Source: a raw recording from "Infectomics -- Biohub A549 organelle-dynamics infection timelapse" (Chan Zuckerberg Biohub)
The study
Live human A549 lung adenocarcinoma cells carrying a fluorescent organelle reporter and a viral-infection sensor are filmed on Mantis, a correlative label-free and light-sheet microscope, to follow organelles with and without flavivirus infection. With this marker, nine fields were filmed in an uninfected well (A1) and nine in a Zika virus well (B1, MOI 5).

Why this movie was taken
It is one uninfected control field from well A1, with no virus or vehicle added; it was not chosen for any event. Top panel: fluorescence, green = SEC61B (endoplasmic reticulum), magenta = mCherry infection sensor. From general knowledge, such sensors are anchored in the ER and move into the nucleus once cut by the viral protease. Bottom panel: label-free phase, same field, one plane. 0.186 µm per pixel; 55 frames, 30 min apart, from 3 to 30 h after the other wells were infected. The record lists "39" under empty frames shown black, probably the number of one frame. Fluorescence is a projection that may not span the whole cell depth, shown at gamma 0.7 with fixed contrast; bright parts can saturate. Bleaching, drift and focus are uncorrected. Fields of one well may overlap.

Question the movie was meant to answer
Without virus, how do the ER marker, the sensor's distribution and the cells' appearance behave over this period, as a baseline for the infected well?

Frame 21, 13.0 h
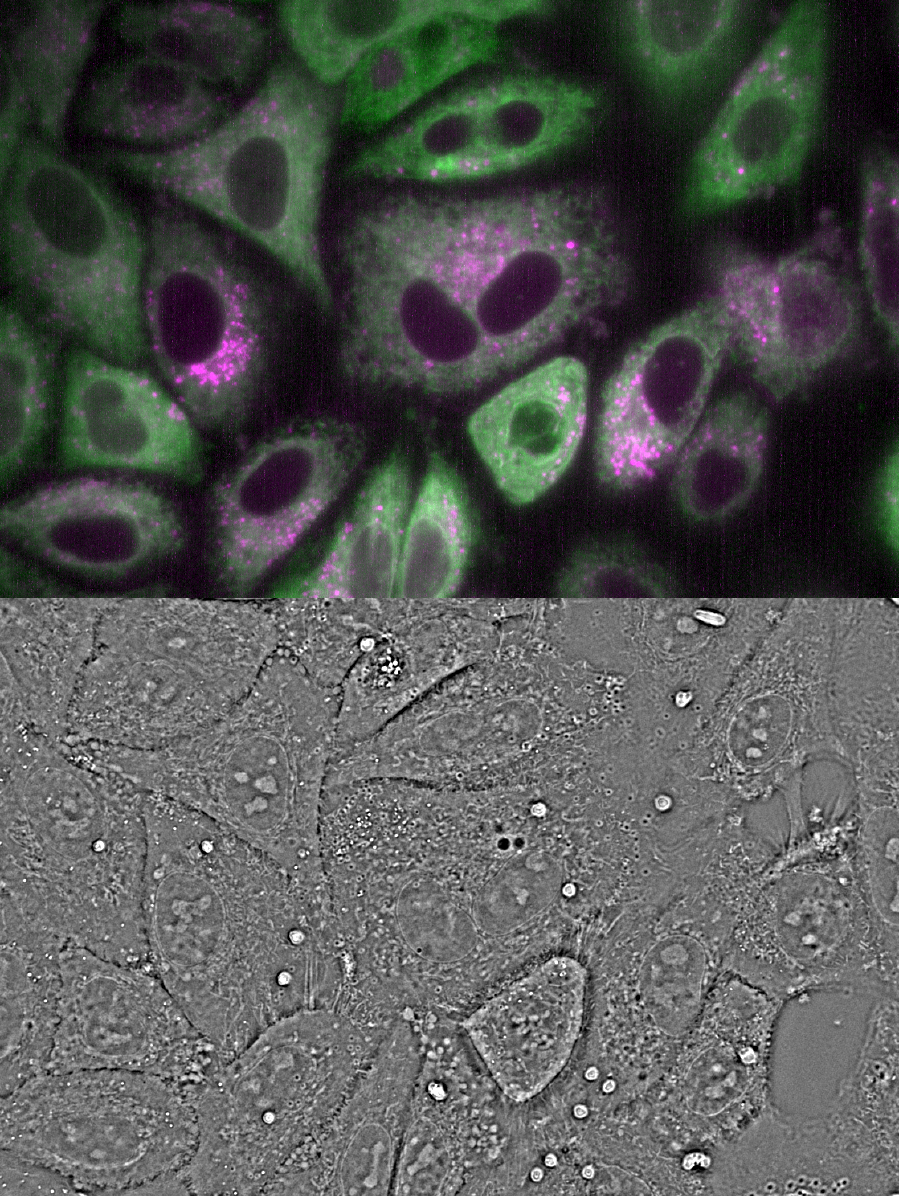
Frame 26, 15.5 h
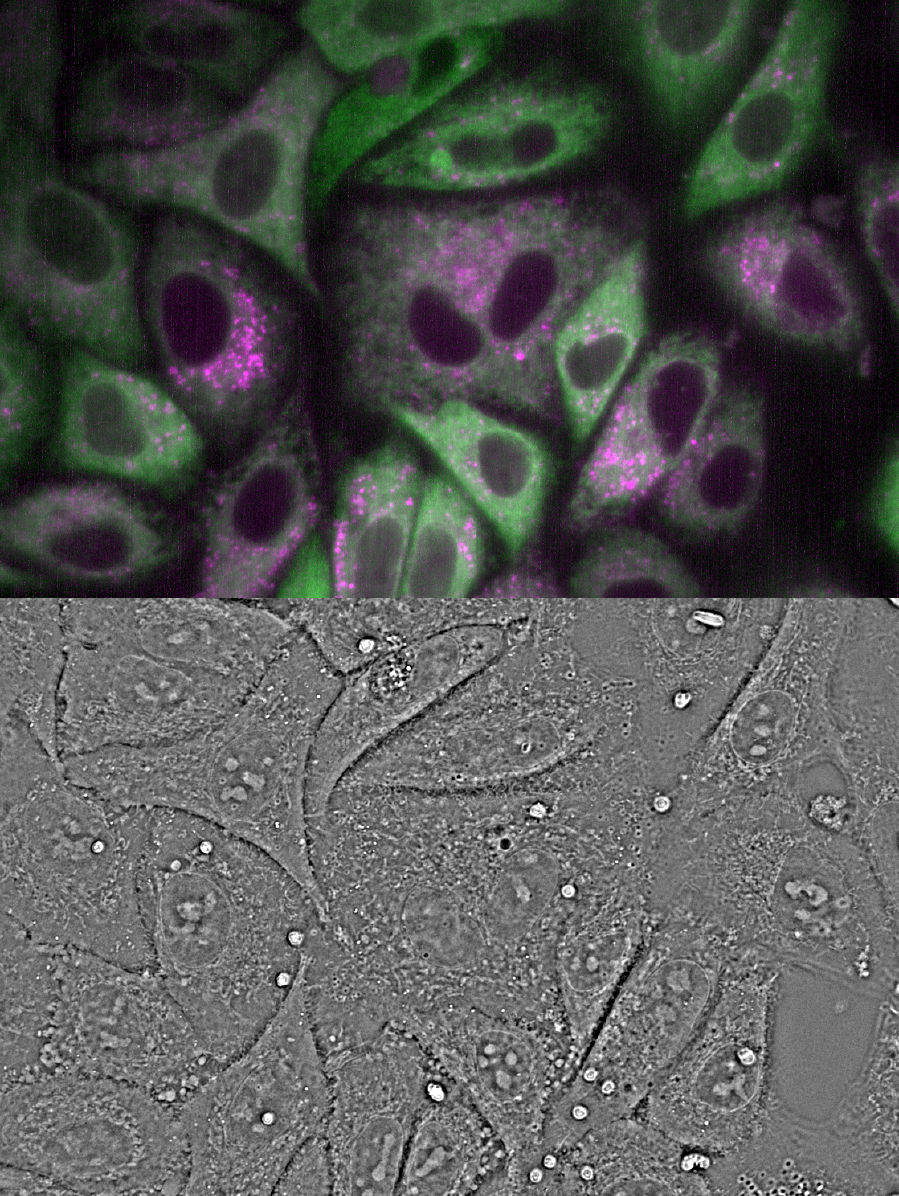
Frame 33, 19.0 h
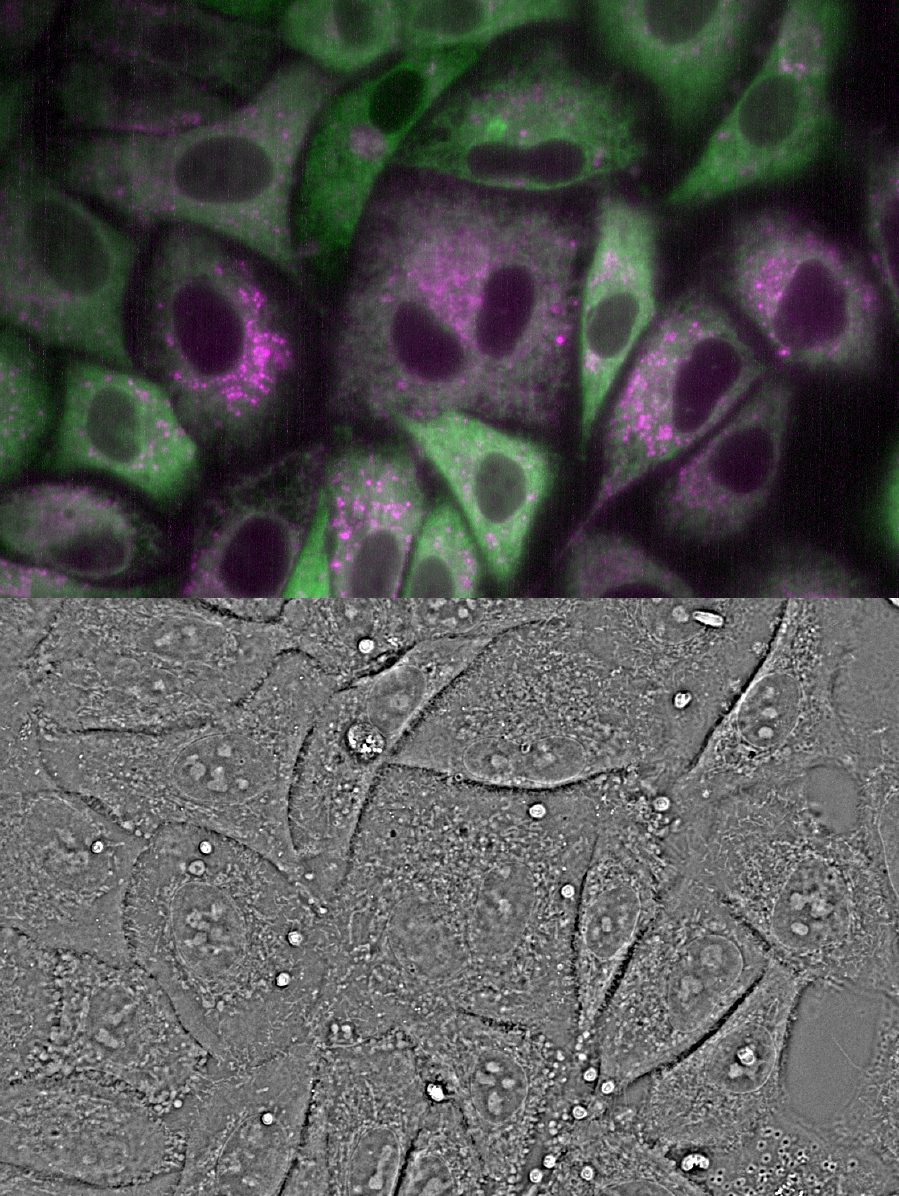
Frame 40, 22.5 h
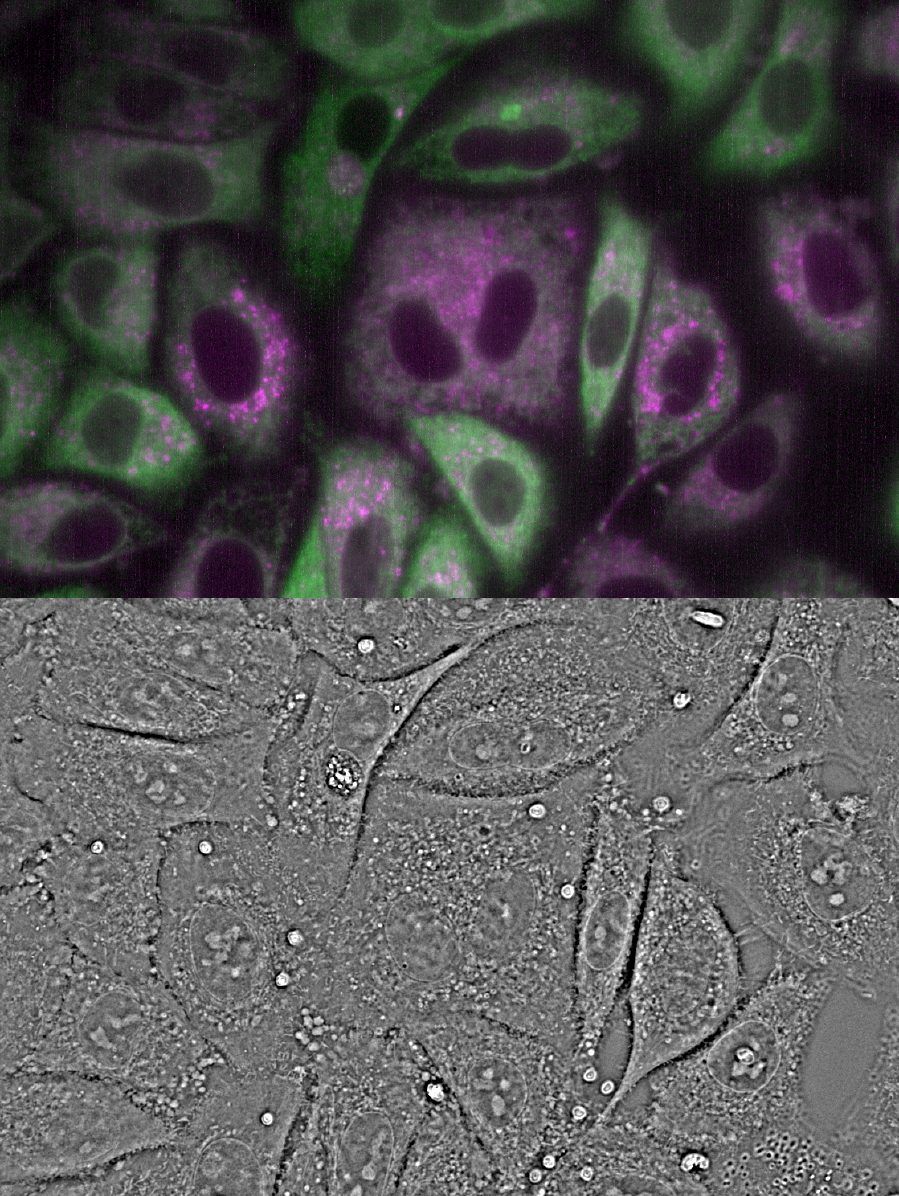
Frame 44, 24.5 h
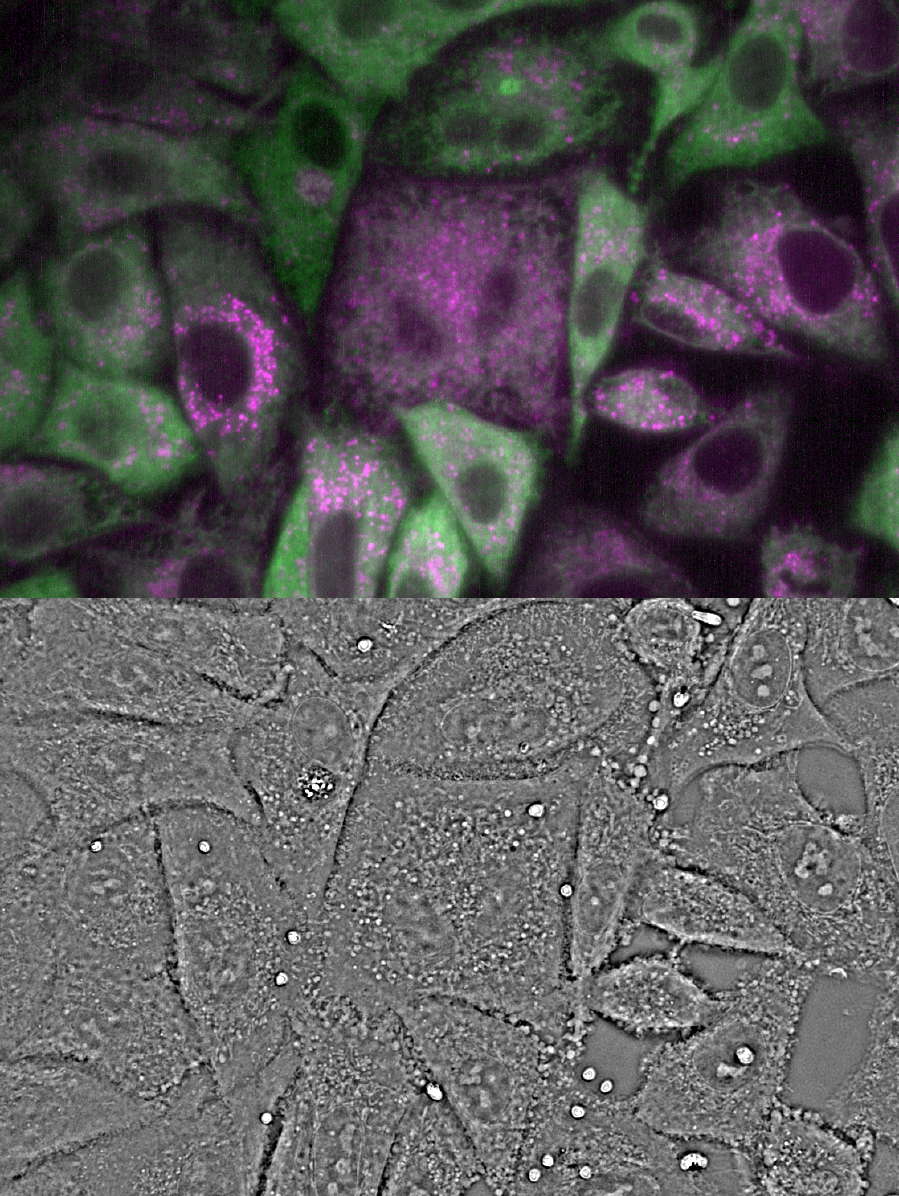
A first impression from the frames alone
Binucleate cell changes state slowly: granularity grows and mCherry rises against SEC61B. Seen: at 3.0 h the cell has lacy SEC61B-rich lamellae and a modest mCherry cluster beside its nuclei. From about 13 h phase granularity increases, its edges become straight and polygonal, and by 24.5-30 h mCherry puncta fill almost the whole cytoplasm while SEC61B looks weak. The earlier measurement gave about a fourfold rise in mCherry/SEC61B, twice the field's change. Neighbours imaged identically stay greener and less granular. Inference: lysosomal expansion, autophagy of ER, lipid storage or a senescence-like programme in a probably tetraploid cell. Shared bleaching explains only part of it.

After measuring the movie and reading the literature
Fading green and a focus jump mimic change
A big cell with two nuclei turns from green to magenta over a day mainly because its green label fades and, late on, because red spots jump at one time point in every control field; a one-nucleus cell that went on to divide showed the same colour change, though not the same late granules.

No mechanism could be tested: there is no bleaching control, z-stack or lysosome, lipid or senescence marker. One part of the observation, the late granules, remains unexplained.

The large binucleate cell does turn from green to magenta. Its mCherry/SEC61B ratio rises about fourfold (0.54 to 2.30), more than the field (2.4-fold) and more than all four neighbours followed from the start. Allowing for a too-high black point leaves at least 3.3-fold. The change is mainly loss of green, 3.4-fold, while mean mCherry changes 1.2-fold. Green falls in all six movies opened, consistent with bleaching, though its partial recovery after frame 42 shows that bleaching is not the whole story.

The colour change is not peculiar to this cell. In field_A_1_000002 one mononucleate cell with a similar starting ratio (0.61) reaches 2.95, gains red puncta and divides. That is one closely matched cell; two further mononucleate cells in other fields reach 2.0 and 2.5, the second probably as a daughter. Three other binucleate or lobed cells remain comparatively green, yet all four binucleate cells rose more than their field, as did four of six mononucleate cells. These numbers cannot settle whether nuclear number matters.

The surge of puncta begins abruptly. Density in this cell is flat or falling until frame 43, then doubles in one frame (15 to 33). The same interval holds the largest usable spot jump in five of five control movies, but not in the infected one. Frame-to-frame phase correlation, which is label-free, is lowest at that step in three of five control movies and second and fourth in the others. I infer a plane or projection change. Against a simple version, the infected movie also dips there without a spot jump, and nuclear filling is clear in only three of six cells. The projection may not span the cell, so it could produce this. Spots keep climbing afterwards, so some real accumulation is likely.

Phase granularity does not begin at 13 h. It is flat or lower until about frame 45, then climbs to 18.9 in this cell and 18.2 in the binucleate neighbour, versus at most 16.5 in the mononucleate cells measured. The matched dividing cell did not show it. This is the part that survives, in very few cells and chosen afterwards. Whether these granules are lysosomes, lipid or a changing phase plane is unknown.

Red puncta alone need no special programme: mCherry is known to persist in lysosomes and to form LC3-positive puncta. Ratios and spot counts from this dataset need bleaching correction and a break at frame 43/44 before the wells are compared. All controls come from one well.

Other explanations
1. State change particular to this large binucleate cell (senescence-like, tetraploid). For: largest fold in its field; no division in 27 h; late granules in 2 of 2 binucleate cells of the movie (SD 18.9, 18.2) and 17.3 in one elsewhere, against 15.3-16.5 in 6 of 6 mononucleate cells (frame 55; matched cell frame 51, 15.6); the matched dividing cell did not gain granules before division (16.9, 15.7, 15.6 at frames 38, 44, 51). Against: the matched mononucleate cell has the same colour and puncta change and divides; the other binucleate cells stay comparatively green (end ratio 0.98, 1.21, and 0.74 at frame 33). Three cells picked after the fact. About 10%.
2. Gradual real build-up of red vesicles in many cells. For: spots and mean red keep rising after frame 44 in 5 of 5 controls. Against: start is one synchronous frame. Likely a partial cause, about 50%; vesicle identity untested.
3. ER-phagy in this cell. Against: green falls everywhere; two separate reporters, both presumed ER-located, cannot show it. About 5%, untested.
4. Lipid storage. For: late bright phase granules. Against: no stain; granules this bright were already present at frame 1 (13.9 per 10,000 px). About 10%, untested.
5. Sensor activation. Nuclear mCherry as in the infected well is not seen; the nuclear signal rises in both channels at the step. Rejected.
6. Black-point clipping: at most reduces 4.0 to 3.3. Insufficient alone.

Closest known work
Nearest opened: PMC3931630 (passages): mRFP/mCherry persists in lysosomes and is cleaved from fusions there. Same: persistent red puncta expected without a special state. Differs: lysosomal fusions, not an ER sensor.
PMC13399571 (passages): mCherry puncta overlap LC3B in HeLa and HepG2. Differs: plain mCherry, other cells.
PMC9640912 (passages): FlavER flavivirus protease reporter; mock cells show no nuclear translocation and no ER signal rise. Same kind of sensor and control; differs: DENV, U2OS, colours reversed, no puncta or drift in the passages read.
PMC6199859 (passages): staurosporine makes flat polyploid A549 cells, beta-galactosidase only residual. Differs: drug-induced, no organelle ratio.
PMC11864615 (passages): Halo-GFP tandem reporter for ER delivery to lysosomes, the kind of reporter a real test needs.
Not opened: PMC11269155 (polyploid giant cells), PMC13485560 (mCherry-Sec61B ER-phagy).
Left as new: only the late granule rise in three binucleate cells, untested.

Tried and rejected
My earlier claim that phase granules follow the frame 43->44 step failed: SD is flat across it in this cell (14.9->15.0) and falls in four of six cells. My claim that the matched cell copies the phase course failed once measured before division; the earlier frame-55 value (19.3) came from daughters after division. My claim that binucleation does not predict the ratio is withdrawn: 4 of 4 binucleate cells rose above field, but so did 4 of 6 mononucleate cells. A low spot threshold counted noise (9-11 per 1000 px everywhere); the stricter one collapses in the visibly blurred frames 28 and 34 and detects the late puncta. Total phase maxima were uninformative. The upper-left mononucleate cell was lost before frame 55. Green saturates in 33% of the lower mononucleate cell at frame 1, so its 3.0-fold is an underestimate; main cell under 2%. The field_A_1_000001 mononucleate cell is followable to frame 30 and seems to divide near frame 36, so its later values may be a daughter. The a check script stopped on an error and was redone in a check.

